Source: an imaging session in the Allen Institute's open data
# Four motor cortex cells fire as water arrives, and drinking hushes the rest

For ten minutes, one neuron in a mouse's motor cortex controlled a water spout, and the mouse was rewarded on 60 of 64 trials. It looks like a mastered skill. Yet the same activity, replayed from random starting moments, does just as well, and the neuron's strongest signal came just after the spout had arrived, too late to count.

The more telling events involved its neighbours. The 31 recorded cells fell into two camps. Four busy cells peaked as the water came. The other 27 fired rarely, and more rarely still while the mouse drank. Beneath a steady success rate, the cast also changed: one busy cell switched on and later off, another faded, and the quiet majority gradually doubled its measured rate.

## The circuit and the task

Layer 2/3 of motor cortex is a network of excitatory pyramidal cells held in check by local inhibitory neurons. It combines sensory and frontal input and passes the result to the deep layers that command movement. A brain–computer interface tests how flexible this network is, by making reward depend on one cell chosen by the experimenter, the conditioned cell.

Each trial began with the spout withdrawing out of reach, followed at once by a tone. Whenever the conditioned cell's fluorescence exceeded a threshold, the spout stepped closer, faster for a brighter signal. Eleven steps within ten seconds brought it into position, and the next lick released water. The next trial waited until the cell had quietened. In other mice, this procedure roughly doubled the conditioned cell's activity within 40 trials while leaving most neighbours unchanged (Daie and colleagues, 2026, preprint).

This mouse was a three-month-old female whose earlier training is not recorded. The cells lay about 125 µm deep in primary motor cortex, in a field half a millimetre wide, and were imaged 19 times a second. Two other cells were tried briefly before the main run described here.

The mouse carried a red calcium indicator, jRGECO1a, in cortical neurons. She had also been injected to label the noradrenaline axons of the locus coeruleus in green. The records do not say which colour was measured, and the logged laser wavelength would suit green better. But those axons are known to share a strong common signal (Collins and colleagues, 2023). The traces here were nearly independent of one another, with the brief transients typical of the red indicator (Dana and colleagues, 2018). I therefore treat them as cortical neurons, probably pyramidal cells. Percentages of fluorescence below are changes from each cell's resting level.

## Four cells produce more than half of the activity

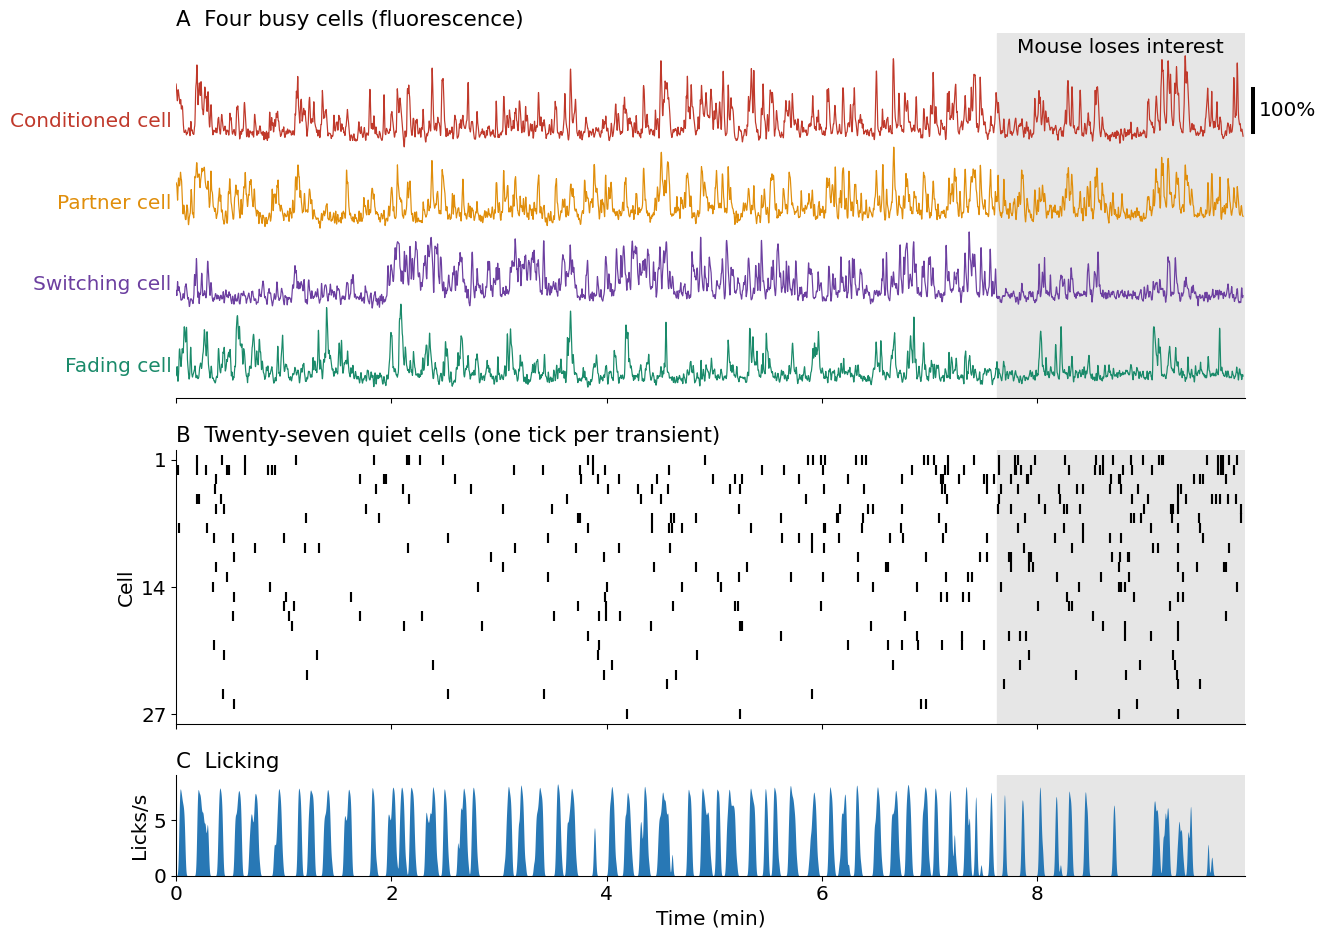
The 31 cells produced 949 calcium transients, meaning rises of at least four times the noise, each probably a short burst of spikes. Four cells produced 57% of them, at 11.5 to 15.4 per minute each. The other 27 ranged from 0.4 to 4.3 per minute, with a median of 1.4. No cell fell in between. Besides the conditioned cell, I call the busy cells the partner, the switching cell and the fading cell, for reasons that will appear.

A typical transient reached 78% in a busy cell and 43% in a quiet one, and lasted about 0.8 seconds in both. Quiet cells were nonetheless capable of strong firing: the largest transient of the session, 223%, came from one of them. Their transients decayed with a time constant of about 0.3 seconds.

Sparse firing is familiar in layer 2/3. In whisker cortex, most cells stay silent during a task, and inhibition helps to keep them so (Gauld and colleagues, 2024). The likely explanation here is similar: a few cells sit near firing threshold, and the rest cross it only occasionally. These cells were picked by hand and single spikes probably went unseen, so four in 31 is not a census of the layer.

## The busy cells fire as the water comes

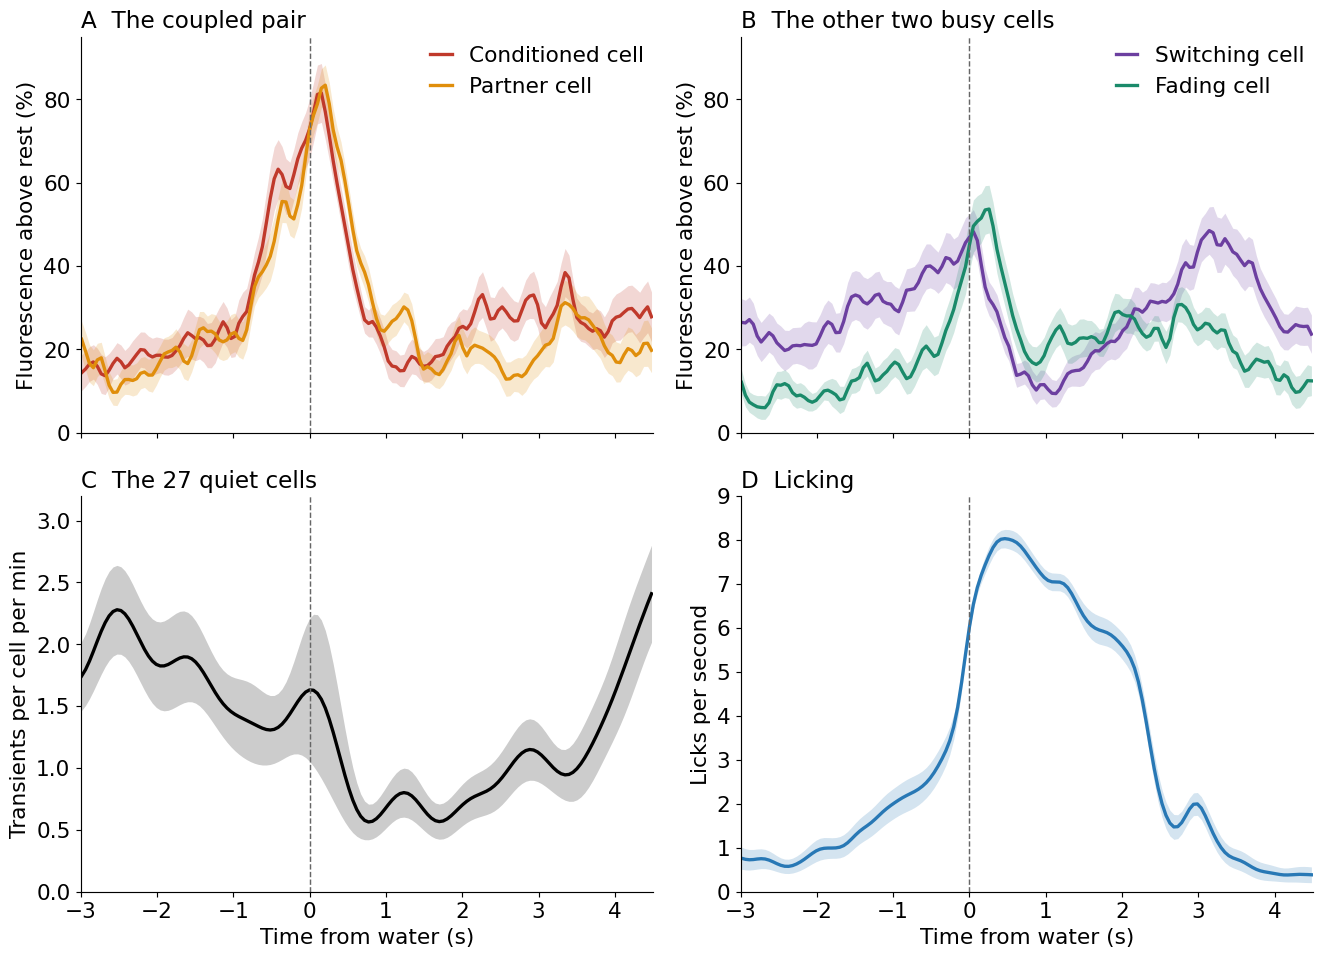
All four busy cells peaked within about a quarter of a second of water delivery (the curves show means over trials, with standard errors). The switching cell built up over the preceding two seconds and peaked at 48%, 0.05 seconds after the water. The conditioned cell peaked at 81% after 0.15 seconds, its partner at 83% after 0.21 seconds, and the fading cell at 54% after 0.26 seconds. These gaps are only a few frames, so the order is tentative. Calcium lags spikes, so the firing itself probably straddled the rewarded lick.

These cells did not simply follow the tongue. Between one and two seconds after the water, the mouse was still licking more than six times a second, but the four had dropped to 16–24%. The switching cell dipped deepest, and then rose to a second peak about three seconds after the water, as drinking ended and the next trial began.

The tone and the spout's withdrawal did little. The conditioned cell changed by only 1% after them, and the partner, up 11%, was the only cell clearly excited. Tone, water and licks together predicted 13–23% of each busy cell's fluctuations in held-out stretches of the session, and under 3% for every quiet cell.

The busy cells thus seem to mark the transition from waiting to drinking. They could be driven by the spout touching the whiskers, by the command to start drinking, or by a shift of posture. Arrival and water were usually only a tenth of a second apart and the body was not filmed, so this session cannot choose among these.

## Drinking hushes the quiet majority

As the busy cells' burst subsided, the quiet cells reached their lowest rate. While the mouse waited for the spout, each produced 2.05 transients per minute. While she drank, from half a second to two seconds after the water, the rate fell to 0.54, a drop of about three quarters. Odd and even trials gave nearly the same result, and a drop this large essentially never appeared when rewards were shifted in time (p < 0.001).

The hush could begin before any water came. When the mouse licked early at the approaching spout, the quiet cells produced 0.74 transients per minute, against 1.88 at moments in the same part of the session when she was not licking. Licks register only when the spout is near, but a near spout without licking brought no hush. The suppression therefore goes with licking, or with expecting water, and does not need the reward itself.

Average fluorescence fell during drinking in 25 of the 27 cells, reliably so in 17. One cell brightened slightly. Six cells showed no reliable change in any phase of the trial, including the most active of the quiet cells.

The dimming was only about 3%, and licking does shake the brain, so motion is a serious rival. Sideways movement, sampled once a second, was small: about 0.4 µm during drinking and 0.3 µm during waiting. Making up for the dimming still left drinking at only 0.81 transients per minute, and the largest transients became scarce in about the same proportion as the rest. The slight dimming could come from movement in depth or from surrounding nerve fibres. The loss of large transients is hard to explain that way.

A probable mechanism is inhibition recruited by the action. In a nearby premotor area, fast-spiking inhibitory cells start firing earlier than pyramidal cells during licking and continue for longer (Giordano and colleagues, 2023). Such inhibition could both silence weakly driven cells and cut short the busy cells' burst. A withdrawal of excitation when the body settles to drink would look the same. The two camps were only weakly opposed from moment to moment (correlation −0.17), which suggests that both follow the animal's behaviour more than they suppress each other.

## The conditioned cell has a partner

Most pairs of cells were almost independent. Among 465 pairs the median correlation was 0.05, and all but one were below 0.4. The conditioned cell and its partner stood alone at 0.63, with no measurable delay between them. The partner fired within 0.3 seconds of 46% of the conditioned cell's transients, against 15% by chance.

Their common response to the task explains little of this, since the correlation was still 0.54 with that response removed. It was weaker, 0.34, during waiting. Nor did this run build it: it was 0.59 over the first 25 trials and 0.61 over the next 25, rising to 0.73 only in the last 14.

The two are probably separate neurons. Their frame-to-frame noise was unrelated, which argues against overlapping measurements, and 14 of the conditioned cell's 90 largest transients passed with little sign in the partner. Their positions are unknown, so a cell body and its own dendrite cannot be wholly excluded.

In mouse cortex, the few strong synapses tend to join similarly tuned cells (see Buchholz and colleagues, 2023). This pair may share strong inputs or excite each other. Either way, a reward earned by one cell usually also followed activity in the other, so the circuit may have had little means of telling which was responsible.

## The conditioned cell earns water without timing its activity

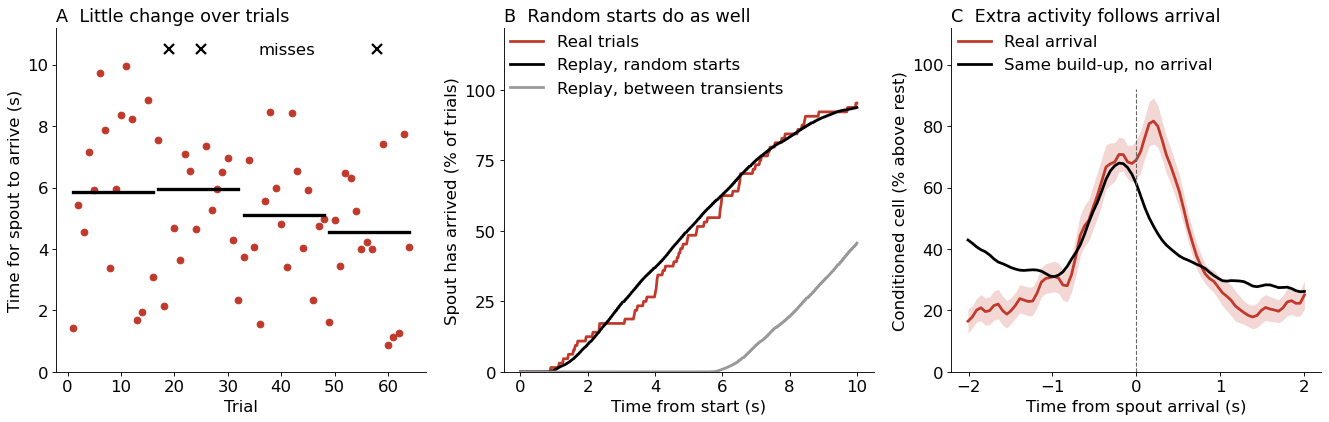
The spout arrived on 61 of 64 trials, including all of the first 18. Mean travel time, counting misses as ten seconds, fell from 5.8 seconds in the first quarter of the session to 4.6 in the last (black bars), but trials varied too much for this trend to be convincing (p = 0.10).

Replaying the cell's fluorescence through a rule fitted to the spout reproduces the real travel times closely (correlation 0.96). Replayed from random starting moments, the same activity succeeds 94% of the time, against 95% in reality, and takes 5.2 seconds on average, against 5.4. The cell therefore did not time its activity to the start of a trial, although the task may have raised its activity overall. It averaged 17% while it controlled the spout and 33% during the rest of the trial cycle, partly because any large burst soon ended its period of control.

Its peak came about a quarter of a second after the spout arrived. Some activity near arrival is guaranteed, because activity causes arrival. But when the cell built up in the same way at moments with no arrival, it then fell, averaging 43% over the next half second or so. After real arrivals it climbed further and averaged 71%. Even on the third of trials where the spout crept in with the least help, the cell rose from 14% just before arrival to 51% after the water. The conditioned cell was probably responding to the outcome, or to the movements it prompted, as well as causing it.

The threshold was also generous. Between transients, noise and undetected small events exceeded it in 19% of frames, enough to complete about 45% of replayed trials, though almost none in the cell's most silent stretch. The cell tried just before this one makes the point starkly. It earned one reward in 12 trials. After the threshold was lowered by about 8% and the gain raised, it earned four in four without a single detectable transient.

There is some evidence of change. The conditioned cell's mean activity rose from 20% in the first 25 trials to 30% in the next 25 (p = 0.04 for the trend). No cell gained more, and the typical cell gained nothing. But the partner and the switching cell rose about equally, and the conditioned cell's rise in the last second before water, from 49% to 59%, was not reliable (p = 0.17). This could be a weak version of the sparse increase reported in other mice, or a change unrelated to learning. My guess is that a cell which succeeds from the first trial puts the circuit under little pressure to change.

## One cell switches on within seconds

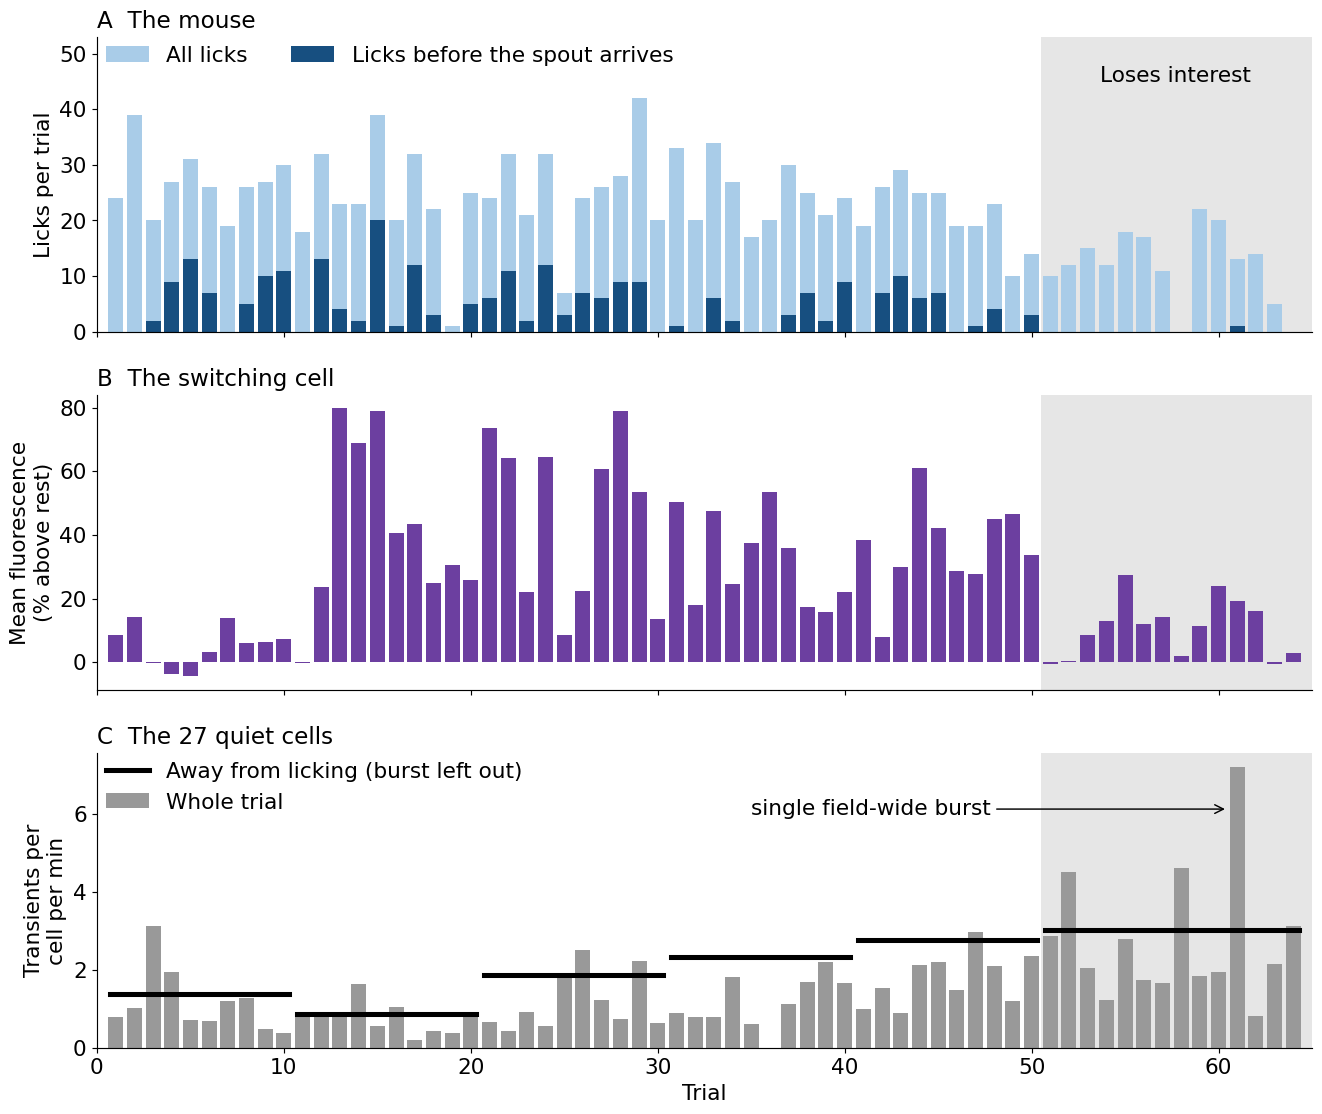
The largest change in the session belonged to a cell with no control over the spout. For the first two minutes the switching cell averaged 2% above rest. During a bout of early licking on trial 12 it came on abruptly, and it averaged 37% from then until trial 50. Its transients went from 7.7 to 18.7 per minute and grew larger.

The measured behaviour does not explain this. The mouse made about five early licks per trial both before and after the switch. Beforehand, the cell stayed at rest during those licks. Afterwards, it averaged 57% during them. The image moved sideways by only 0.4 µm across the switch, and the other cells showed no comparable lasting step. The cell's lowest fluorescence did rise by 15%, so a small shift in depth may have contributed.

The fading cell went the other way, and gradually. Its rate fell from 14.2 to 8.2 transients per minute between the first and last thirds of the session, while its resting brightness held steady. The busy group therefore changed its make-up within minutes, even as the success rate stayed flat.

One guess is that the mouse adopted a new posture or paw movement on trial 12, which the switching cell reports. Another is that the cell's synapses or excitability changed suddenly. I favour the first, because the cell later switched off just as abruptly when the mouse's behaviour changed.

## The quiet cells grow busier well before the mouse loses interest

At about trial 50 the mouse seemed to lose interest. She had licked ahead of the spout's arrival on 38 of the first 50 trials, and did so on only one of the last 14. Licks per trial halved, from 24 to 12. Her typical delay in collecting water tripled, and once she left it for nine seconds. Counting the earlier runs she had taken more than 50 rewards by then, so fading thirst is the likely cause. The spout kept arriving regardless, on 13 of those 14 trials, and she still drank on 12.

The switching cell fell back to 8% at this point. The busy group as a whole went from 14.7 to 9.9 transients per minute, mostly through the switching and fading cells. The conditioned cell and its partner kept their mean fluorescence, at about 26%.

The quiet cells produced 1.2 transients per minute in the first 50 trials and 2.6 in the last 14, with 24 of the 27 increasing. But they did not wake when the mouse lost interest. At moments more than a second from any lick, their rate was 1.1 per minute in the first 20 trials, 2.1 in the next 20, and already 2.8 in trials 41 to 50, when she was still licking early on most trials. Afterwards it was 3.0. The late rise thus combines a slow climb with less time spent hushed by licking. Across ten-second periods their rate did run opposite to licking (correlation about −0.4), but this was the same brief hush, and it vanished when the moments around licks were left out.

One late moment was exceptional. On trial 61 the spout rushed in within 1.1 seconds, and 12 quiet cells lit up within about half a second. At no other time did more than four coincide. Two neighbouring arrivals of similar speed did nothing of the kind. It may have been a startle or a jolt of the brain, and the slow climb does not depend on it.

The cause of that climb is open. Thirst or arousal may have ebbed gradually, relaxing inhibition before the licking changed, and noradrenaline could help set such a state. Drift is a real rival, however. The image slid by 4 µm over the session. Away from licking, the 15 quiet cells that grew slightly brighter went from 2.4 to 4.6 transients per minute, while the 12 that dimmed stayed at 1.0. More firing would brighten a cell, but so would coming into better focus.

This is one ten-minute run in one animal. Its firmest pattern is the fast one, a burst in a few cells as water arrives and then a hush across most of the others. It also shows that a steady success rate can hide large changes in which cells of motor cortex are active.

